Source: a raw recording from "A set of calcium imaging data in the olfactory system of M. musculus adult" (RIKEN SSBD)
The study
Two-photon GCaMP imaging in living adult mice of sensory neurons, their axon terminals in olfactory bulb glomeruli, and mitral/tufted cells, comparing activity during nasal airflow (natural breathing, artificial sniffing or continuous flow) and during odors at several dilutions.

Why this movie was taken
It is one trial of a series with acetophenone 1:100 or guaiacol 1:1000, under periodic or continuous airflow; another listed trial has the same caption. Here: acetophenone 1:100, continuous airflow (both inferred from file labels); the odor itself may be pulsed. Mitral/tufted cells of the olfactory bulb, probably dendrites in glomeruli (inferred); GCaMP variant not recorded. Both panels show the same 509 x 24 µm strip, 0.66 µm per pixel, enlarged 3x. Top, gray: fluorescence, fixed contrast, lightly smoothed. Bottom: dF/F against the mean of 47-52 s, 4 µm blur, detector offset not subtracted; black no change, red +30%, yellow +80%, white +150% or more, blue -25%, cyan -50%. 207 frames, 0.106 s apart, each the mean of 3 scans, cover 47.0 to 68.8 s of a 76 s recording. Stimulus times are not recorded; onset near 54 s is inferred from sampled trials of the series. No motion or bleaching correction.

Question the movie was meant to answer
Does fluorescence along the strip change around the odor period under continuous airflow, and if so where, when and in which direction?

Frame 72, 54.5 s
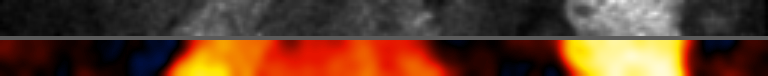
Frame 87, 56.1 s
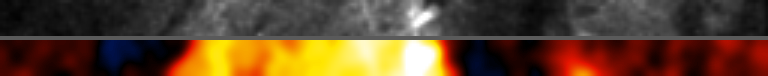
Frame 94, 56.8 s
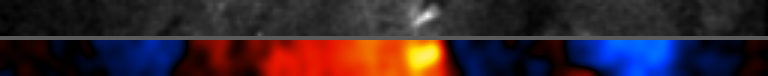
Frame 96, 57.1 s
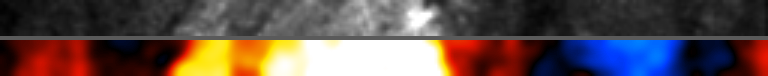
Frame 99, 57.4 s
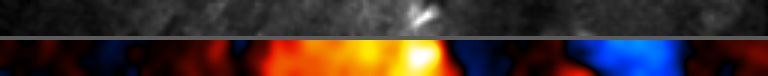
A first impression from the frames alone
Adjacent tufts answer the same pulses with opposite trends. The near part starts strongest and loses amplitude with each pulse until it falls below reference by 59.3 s. The far part grows over the first three pulses and then holds its peaks and troughs. The border is sharp, so a global change in odor level, indicator or focus cannot explain both trends. Different receptor affinities with different adaptation are plausible; inhibition building in one glomerulus while the other facilitates is an alternative.

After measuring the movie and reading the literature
One glomerulus falls silent while its neighbor pulses
In three of three acetophenone recordings of one mouse brain strip, one patch of smell-processing dendrites weakened within two to six odor pulses and then stayed dim and quiet for at least eight seconds, while the patch touching it grew once and kept answering every pulse.

What could not be tested comes first: no sensory-terminal imaging, dilution series or pharmacology accompanies these movies, and all six appear to show one strip in one mouse. The cause below is therefore inferred.

Each glomerulus of the olfactory bulb gathers one receptor type, and mitral/tufted dendrites there carry its output. Two touching patches meet the same ten acetophenone pulses, about 0.6 s apart. The near patch peaks at 116 display units, then 111, 88, 69, 44 and 10, and sinks below its pre-odor level. The far patch steps from 57 to 80 and then holds 81-85. The change of behavior takes about six columns, or 4 um. Near declines in 21 of 21 columns and far rises in 38 of 38, in 3 of 3 acetophenone movies. The observation stands, but the far trend is mostly one step and a plateau.

Averaging three scans and 0.1 s sampling can blunt single peaks, but cannot make adjacent columns diverge; the strip is one plane and the movie an excerpt, so final recovery is unseen. Motion, saturation and clipping are excluded; a z-shift cannot be measured, though neighbors stay stable.

Guaiacol is the useful control. In 3 of 3 movies far pulses strongly while near hardly responds and falls only about one standard deviation, so far activity does not suffice to silence near. The far step also occurs in 6 of 6 movies with both odors, which suggests first-pulse delivery or indicator summation rather than facilitation. Far itself declines 13-15% under continuous guaiacol.

A feature missing from the first note is the silence that follows. Near loses its spontaneous fluctuation in 3 of 3 acetophenone movies, beyond what dimming predicts. In the one periodic acetophenone movie its airflow-locked signal falls from about 4.6 to 0.3 and stays lost to 68.8 s, while columns 36-56 keep 14. Against a general rule, the third patch, which also collapses, regains airflow locking by 66-69 s, and some other patches lose part of theirs without collapsing.

The best-supported account is two glomeruli with different receptors, one driven so strongly that its input or output fails. Sensory neurons held depolarized by lingering odor would explain the joint loss; intraglomerular inhibition, mitral/tufted block and inhibition from unseen glomeruli remain open. Affinity is plausible but untested.

The nearest paper opened, PMC8474650, already reports glomeruli that adapt to different degrees and some that switch to suppression, in output rather than input. What remains new is the speed and the joint loss of spontaneous and airflow signals, in one glomerulus. The likely source paper could not be read. Imaging terminals in this glomerulus across dilutions would locate the failure.

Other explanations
1. Lateral inhibition from the far patch: about 5%. Against: in 3/3 guaiacol movies far pulses as strongly (70-90), yet near falls only 1 SD (-7 to -13%) and recovers.
2. Inhibition from acetophenone-activated glomeruli outside the strip: about 20%, not testable here. For: PMC11908152 models and images strong targeted suppression. Against: near is among the strongest responders at first.
3. Far 'facilitation' by circuit plasticity: about 15%. Against: pulse 2 exceeds pulse 1 in 38/38 far columns in 6/6 movies, both odors and both airflows, so a weaker first delivery or indicator summation is simpler. Also, far is not non-adapting: its tenth pulse is 0.85-0.87 of its second in the two continuous guaiacol movies, 1.03-1.16 in the other four.
4. Receptor affinity differences: plausible part of the best explanation, untested (one dilution per odor).
5. Motion, bleaching, saturation, black clipping, neuropil: <3%. A pure z-shift cannot be measured, but near stays bright and lively in guaiacol trials.

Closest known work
Nearest: PMC8474650 (opened), mitral/tufted glomeruli and sensory input during repeated odor. Same: very different degrees of adaptation between glomeruli; 18/500 glomerular measurements switch from increase to suppression while others in the trial respond. Differs: pulses 6 s apart, slow first increase in the switching glomeruli, stable input. Left as new, in passages read: the collapse within 2-6 pulses at 0.6 s, with joint loss of spontaneous (3/3 movies) and airflow-locked (1/1 movie) signal.
PMC8578712 (opened in passages): glutamate drive shows adaptation, facilitation and suppression across inhalations, depending on odorant and concentration (citing Moran et al. 2021, not opened). Same kind of diversity; glutamate, not output.
PMC11908152 (opened in passages): non-monotonic mitral/tufted glomeruli, more so when sensitive; concentration effect, said not to be rapid adaptation.
PMC4585128 (opened in passages): 30 s odor lowers later responses by reduced peripheral input, uniformly across response size; here it is glomerulus-specific.
PMC5890244 (opened in passages): acetophenone activates M72; first sniff only. Whether near is M72 is unknown.
PMC13116878 (opened in passages): glomerulus-specific basal activity, partly airflow-driven.
PMC12236928 (opened in passages): affinity-ordered timing.
Lecoq et al. 2009 and Ghatpande and Reisert 2011 (peripheral adaptation) are cited there; not opened.

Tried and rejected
Motion: rejected, with injected-shift control (a check failed on a library argument). Saturation, duplicate frames, black clipping: rejected. Quiet only because dim: rejected, SD relative to mean falls too. Inhibition of near by far: rejected as main cause with guaiacol control. Three-pulse growth: narrowed to one step in 49 and 50. Global loss of airflow drive: rejected, columns 36-56 keep it. Lasting silence as a general rule: rejected, the third patch recovers. Not testable: terminals, dilutions, receptor identity, z-shift.

